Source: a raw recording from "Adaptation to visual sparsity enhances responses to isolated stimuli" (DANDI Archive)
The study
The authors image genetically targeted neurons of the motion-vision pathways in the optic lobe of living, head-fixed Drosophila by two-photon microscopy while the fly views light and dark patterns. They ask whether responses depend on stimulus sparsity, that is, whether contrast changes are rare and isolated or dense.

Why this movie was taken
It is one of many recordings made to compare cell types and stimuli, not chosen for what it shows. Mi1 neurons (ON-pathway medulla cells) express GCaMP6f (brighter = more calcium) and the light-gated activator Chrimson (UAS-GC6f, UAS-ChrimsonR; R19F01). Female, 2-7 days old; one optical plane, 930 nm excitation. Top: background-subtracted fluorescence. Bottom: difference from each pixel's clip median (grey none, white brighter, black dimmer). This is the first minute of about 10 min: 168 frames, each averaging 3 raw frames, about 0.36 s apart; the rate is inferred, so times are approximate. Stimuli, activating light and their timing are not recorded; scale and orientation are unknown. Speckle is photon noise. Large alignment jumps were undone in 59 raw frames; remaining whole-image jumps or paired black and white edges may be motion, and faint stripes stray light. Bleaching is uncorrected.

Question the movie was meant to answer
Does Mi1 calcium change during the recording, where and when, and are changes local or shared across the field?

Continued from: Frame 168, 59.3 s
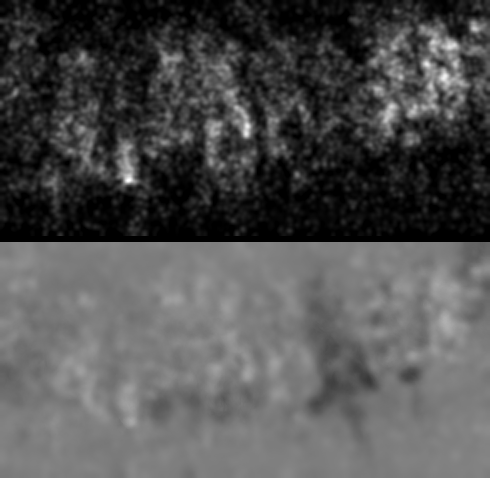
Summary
Mi1 neurons relay brightening through medulla columns. From other work, light reduces L1's inhibitory glutamate release, so Mi1 depolarises, calcium enters and Mi1 excites T4; glutamatergic and GABAergic inhibition both shape this ON response (PMC6845231). Here GCaMP6f reports calcium in many neighbouring arbors, but depth and position also alter its signal.

Signal starts low (0.0 s). Shared pulses then rise near 2.8, 5.0 and 7 s and fall about a second later, swinging between about 30% and 80% of the clip median. Stray light appears mid-scan just before each rise. From 8.5 s signal climbs again and no longer falls: all regions reach about 1.3 times median by 10 s and hold it. The arbors are displaced from 8.9 to 15.6 s, but following them shows the plateau began there. It sinks slowly, then collapses at 33-35.5 s, the fainter side first. Brief waves cross the field from the fainter side to the cluster near 36-37.5 and 44-46 s, and a broad rise in the reverse order follows at 52.5-54.5 s. Between them the fainter side and loops go low (40-43, 47-48 s). From 54.3 s the strands darken, with changed arbor shapes.

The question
Yes, Mi1 calcium changes, on both scales. The early pulses are shared by every region, keep the arbors in place, and follow stray light about every 2 s. Another Mi1 recording without Chrimson shows pulses at nearly the same times, so visual drive is the likeliest cause. The waves near 37, 45 and 53 s pass from column to column and coincide with responses in that recording, so they too are probably visual. The recovery at 48-52 s and the loss after 54.3 s come with altered arbor shapes, so depth change is likelier there. Without stimulus logs none of this is certain, the plateau cannot be assigned to visual input, Chrimson or state, and stimulus sparsity cannot be tested.

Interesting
1. After 8.5 s Mi1 calcium stays high between light pulses that probably continue until about 15 s, and shows no response at 24-28 s, when the other recording responds strongly. Chrimson drive, a change in the fly's state, or GCaMP6f near its ceiling could explain this. Confident in the plateau, unsure of the cause. The Chrimson log, leg tracking, and the same fly without activating light would test it.

2. Rises near 37 and 45 s take about 1.5 s to cross the field, and the one near 53 s runs the other way. A bright edge moving in opposite directions would do this; tissue tilt is the rival. Moderately confident. Stimulus logs with receptive-field mapping would decide.

3. The fainter side and loops fall to about 40% of median at 40-43 s while the cluster stays above 75%. Columns viewing one part of space could share L1 inhibition, or the tissue could tilt. Low confidence. Volumetric imaging with a calcium-insensitive red marker would separate these.

